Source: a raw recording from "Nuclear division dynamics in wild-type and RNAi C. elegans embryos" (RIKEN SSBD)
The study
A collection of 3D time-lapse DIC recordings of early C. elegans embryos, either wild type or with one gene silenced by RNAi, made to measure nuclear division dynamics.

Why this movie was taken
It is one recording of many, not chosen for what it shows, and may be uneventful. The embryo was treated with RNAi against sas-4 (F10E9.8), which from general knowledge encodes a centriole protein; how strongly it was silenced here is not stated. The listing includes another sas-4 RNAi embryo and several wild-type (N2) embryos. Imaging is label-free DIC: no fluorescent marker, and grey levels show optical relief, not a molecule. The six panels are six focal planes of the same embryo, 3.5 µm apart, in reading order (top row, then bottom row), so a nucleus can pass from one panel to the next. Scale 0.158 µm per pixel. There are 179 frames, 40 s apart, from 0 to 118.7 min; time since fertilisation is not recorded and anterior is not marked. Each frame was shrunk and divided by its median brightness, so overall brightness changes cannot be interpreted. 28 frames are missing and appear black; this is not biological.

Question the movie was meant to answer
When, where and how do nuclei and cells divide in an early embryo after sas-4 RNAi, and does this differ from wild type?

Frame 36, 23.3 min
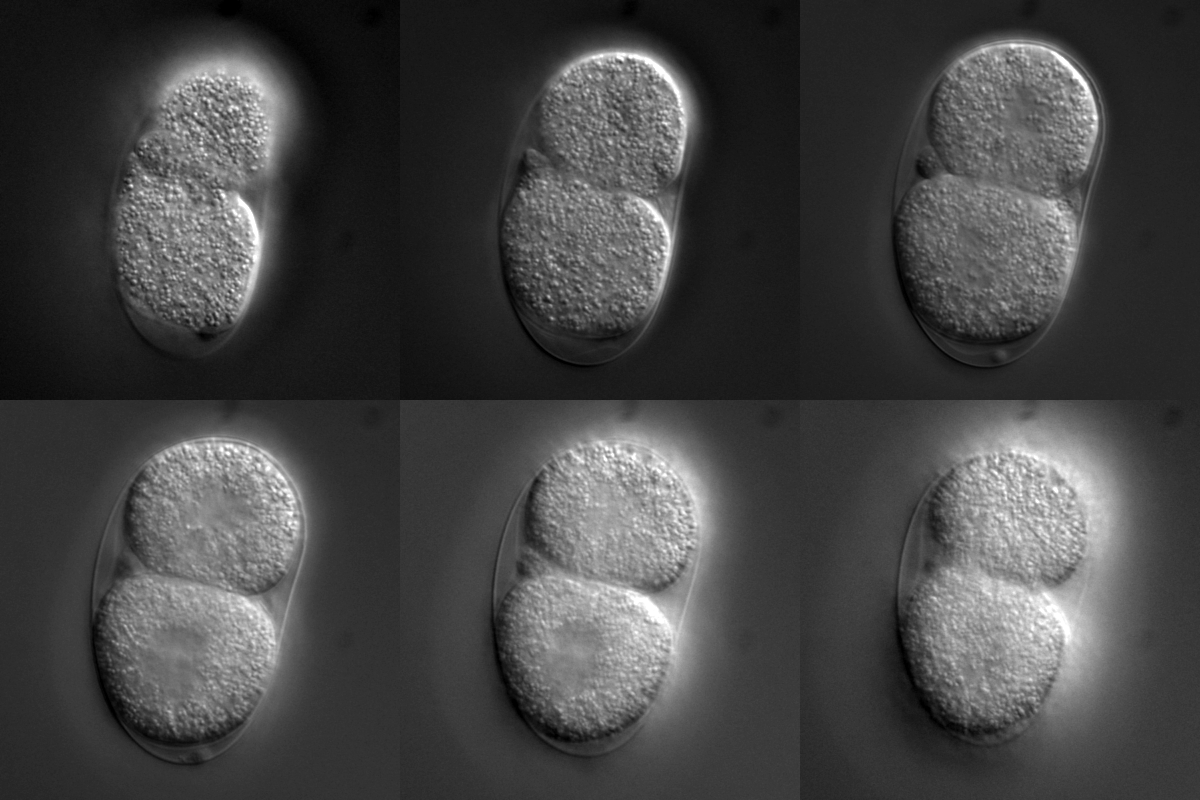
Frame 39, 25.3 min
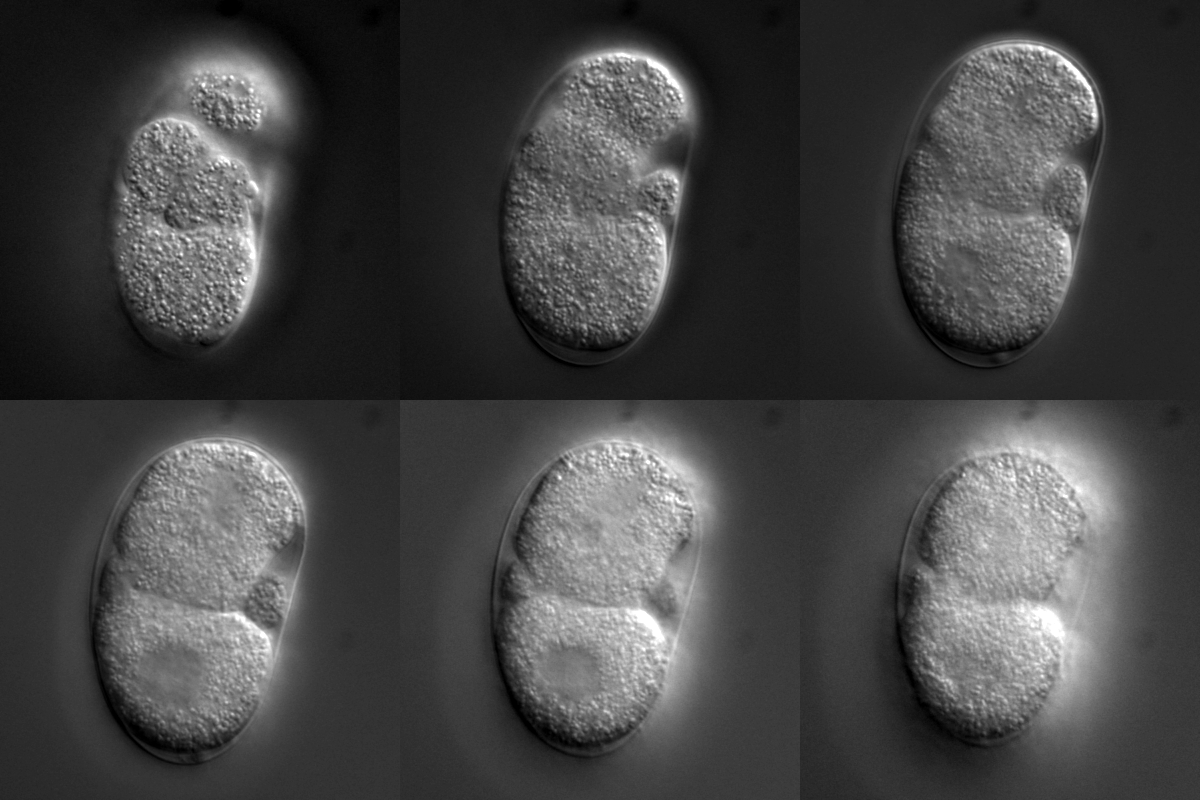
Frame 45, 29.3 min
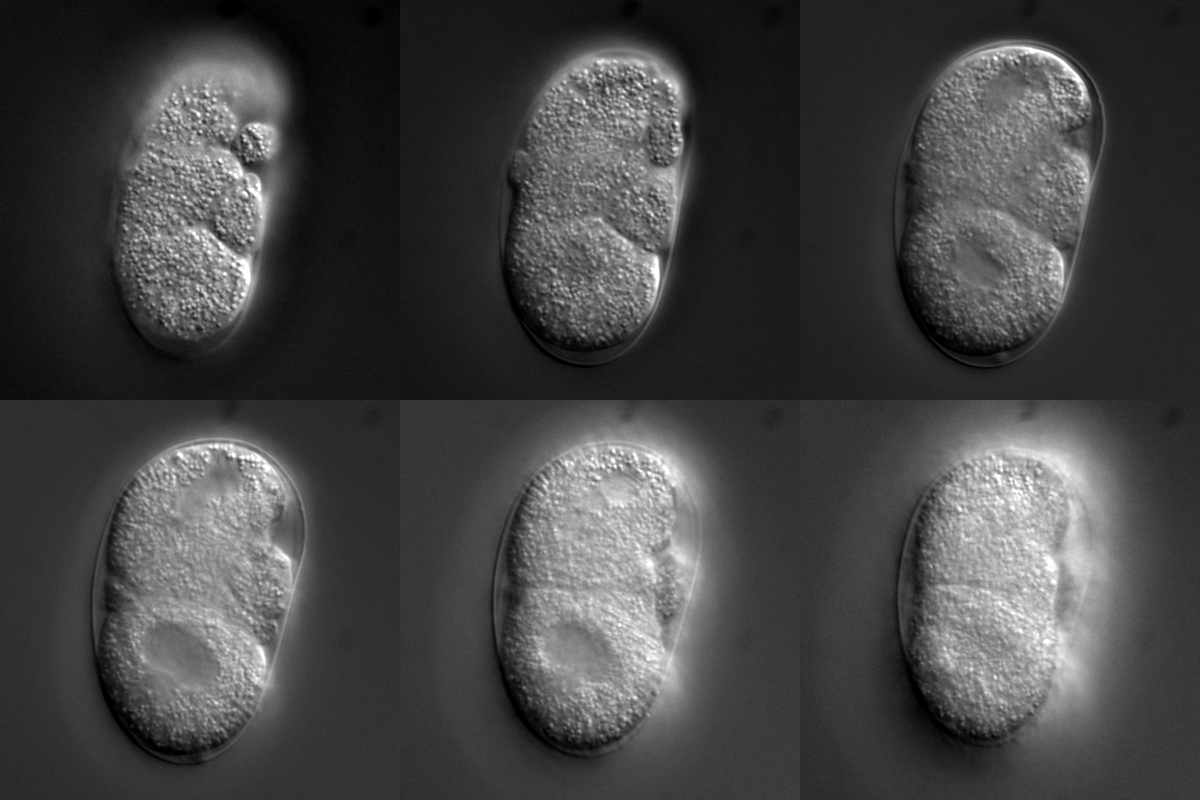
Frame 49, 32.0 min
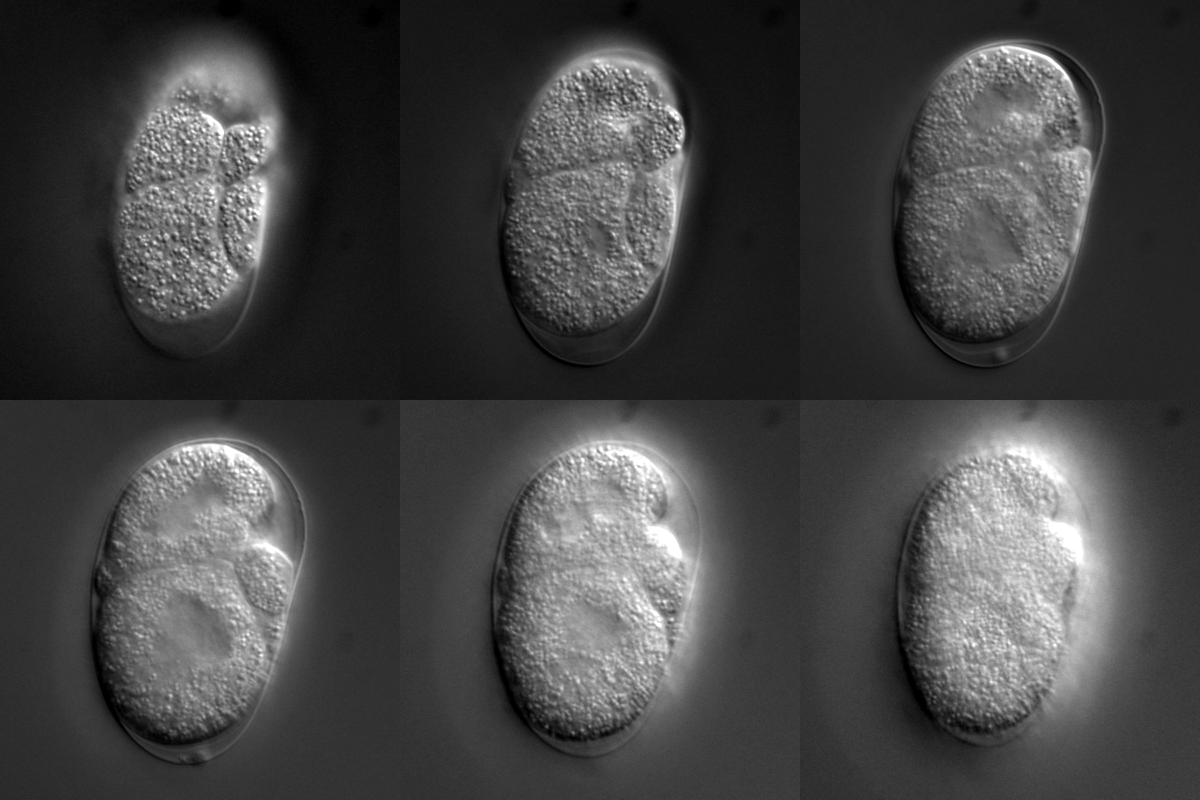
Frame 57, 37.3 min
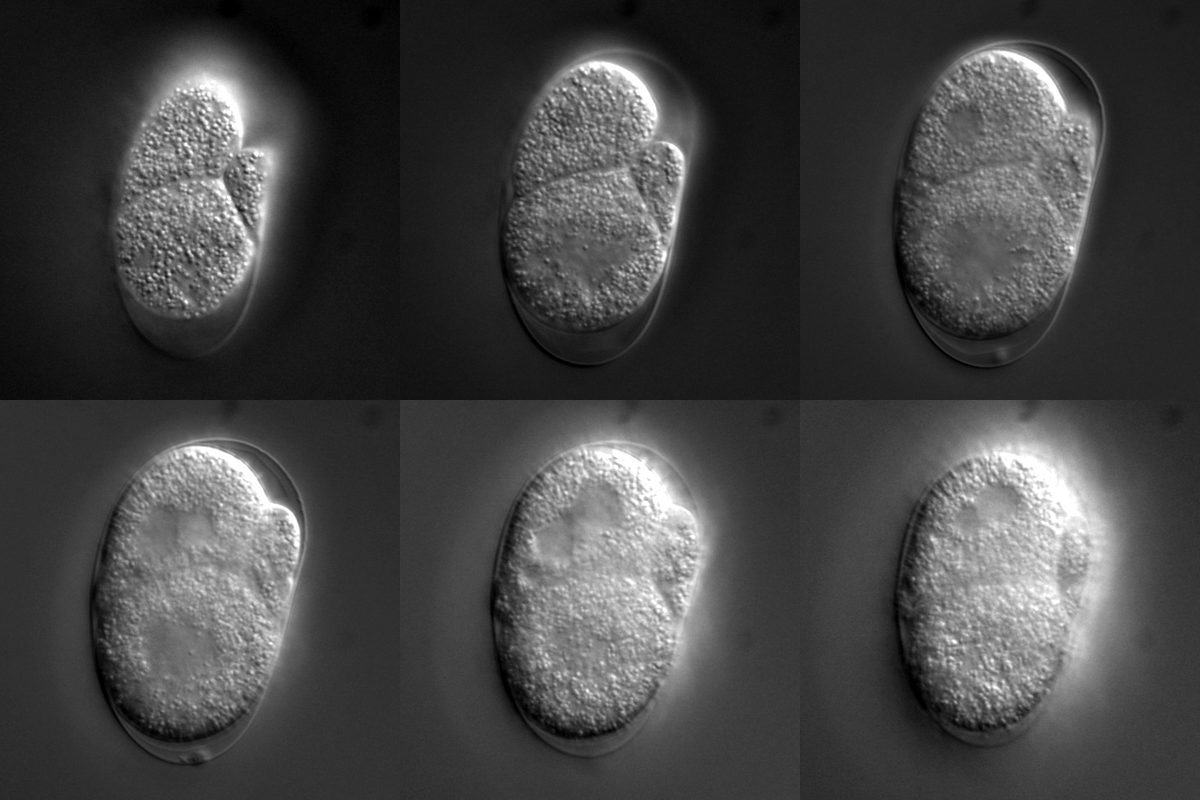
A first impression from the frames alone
The undivided AB and P1 leave two successive failed mitoses at nearly the same time, but enter the next ones about 6-7 min apart. Seen: after the first failed mitosis both cells contract by about 25 min and both have re-formed nuclear regions by about 28-29 min. AB then loses its nuclear outline at about 33 min and P1 at about 39 min. Despite that 6 min entry gap, both contract together at 43.3-45.3 min, so AB's mitosis lasts about 9 min and P1's about 5. The gap returns at the next entry (AB about 53 min, P1 about 60 min). Known: wild-type AB enters mitosis before P1. Inference: the lineage asynchrony is regenerated in interphase without bipolar division, while mitotic exit may be coupled between the cells. Coupling could act through a leaky AB-P1 boundary or mechanically, or the match could be coincidence. It offers an alternative to ploidy for AB's long second mitosis: AB may have been released when P1 exited.

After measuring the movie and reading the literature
Matching division ends need no cell-to-cell coupling
In two of two worm embryos treated to reduce a centriole protein, the first two cells finish one round of division almost together although they start minutes apart; the later cell separates its nucleus in two while the earlier one stays longer in division and fails, and in the rounds before and after they do not finish together.

The decisive tests, marking spindle poles, removing the checkpoint or ablating P1, cannot be made on label-free movies. What follows is timing by eye in two embryos; the cause is inferred.

SAS-4 is needed to build centrioles. After its loss the zygote still divides using sperm centrioles, but AB and P1 tend to form one-poled spindles (established knowledge). The first reader proposed that both cells enter failed mitoses minutes apart yet leave them together, twice.

In round 1 this is not so in either embryo. In the main movie AB's nucleus returns by 23.3 min and P1's at about 28; in the second sas-4 movie the exits are about 3 min apart. A longer P1 delay is what PMC13104992, the nearest paper opened, reports for zyg-1 RNAi.

In round 2 the reader's timing holds, in 2 of 2 embryos. AB enters at about 32.5 min and P1 at about 39; nuclei return at 40.7-42 and 42-43.3. In the second embryo AB enters at about 34 and P1 at 37.3-38, possibly 40.7, and both exit at about 43.3-44. But P1 does not fail. In both embryos it makes two separated nuclei with furrowing, while AB re-forms one large lobed nucleus. The simplest reading is that AB, lacking two poles, is held for about 9 min, and P1, having two, exits in about 3-6, so a late start and a short mitosis end near AB's delayed release.

Round 3 tests coupling. In the main movie AB re-forms nuclei by about 58 min with the P1-derived nuclei still intact. In the second embryo AB re-forms a nucleus at about 61 min while the lower P1-derived nucleus is still intact, although the left one fades near that time and cortical motion peaks together in both regions. So AB does not have to wait for all P1-derived cells, but coupling limited to round 2 or to neighbouring cells is not excluded. AB's third mitosis is no longer than its second, against ploidy as the main cause.

Other evidence is weak or against. The texture measures failed on visible events, so nothing is automated or blinded. Nuclei were viewed plane by plane, so projection cannot have produced them; black frames and 3.5 um spacing limit precision. Wild type divides AB first in 2 of 2 movies, with a gap of about 2 min timed in one.

What may be new is narrow: P1 regains two-way nuclear separation one round before AB, 2 of 2 embryos. I did not find it in print, but the searches were limited, the record holds no analysis, and the database paper and two older checkpoint papers were not opened.

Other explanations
(1) Exit is coupled through a leaky boundary or mechanically. For: round-2 exits within about 2 min, 2 of 2; shared contraction; coincident replicate motion peak in round 3. Against: round-1 exits 3-5 min apart, 2 of 2; round-3 AB exits with a P1-derived nucleus intact, 2 of 2; in the main movie AB's nucleus returns slightly before P1's, so release by P1 is not shown. Coupling that acts only in round 2 is not excluded. About 12%.
(2) AB leaves arrest at its own fixed limit (about 9 min) and P1's short mitosis is unrelated to pole number. About 10%.
(3) Misread timing: outlines fade gradually in DIC, and P1's entry in the replicate may be 40.7 min. This changes gaps by 2-3 min, not the order. About 8%.
(4) P1's two nuclei are merely its pre-existing two lobes kept apart. Against: the lobes merge before the clear zone elongates and splits, and a furrow follows. About 3%.
(5) Ploidy sets AB's long mitosis. Against: AB's third mitosis is not longer. About 2%.

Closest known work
Nearest opened: PMC13104992 (passages read). Same: two-cell embryos with failed centriole duplication (zyg-1 RNAi), AB and P1 timed from envelope breakdown to blebbing or decondensation, P1 delayed more than AB, which our round 1 resembles. Differs: gene, fluorescent markers, and the passages read treat the first failed mitosis only. Left as possibly new: the next round, where P1 gives two separated nuclei, AB does not, and the exit gap shrinks (2 of 2).
PMC1175842 (passages read): related DIC imaging method only.
Abstract openings only, not opened: PMC4501849 (genes controlling division asynchrony), PMC5278433 and PMC10031309 (centrosome duplication defects and their rescue), PMC7290841 (checkpoint in early embryos).
Essex et al. 2009 and Gerhold et al. 2018 are cited within PMC13104992 and were not opened; they may already report later rounds.

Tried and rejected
AB/P1 swap: rejected. Texture kymograph and disk measure: failed on visible events, so not used. Motion energy: does not separate touching cells; its coincident peaks are reported as evidence against the uncoupled reading. Projection artefact: no projection or averaging was used, planes were viewed singly; black frames widen some intervals (22.0-22.7 and 41.3 and 42.7 min in main, 42.7 in replicate) but cannot create or merge nuclei. The 3.5 um plane spacing could hide a small extra nucleus. One script failed (rerun as 33); two searches were refused. After review, replicate rounds 2 and 3 were re-examined.

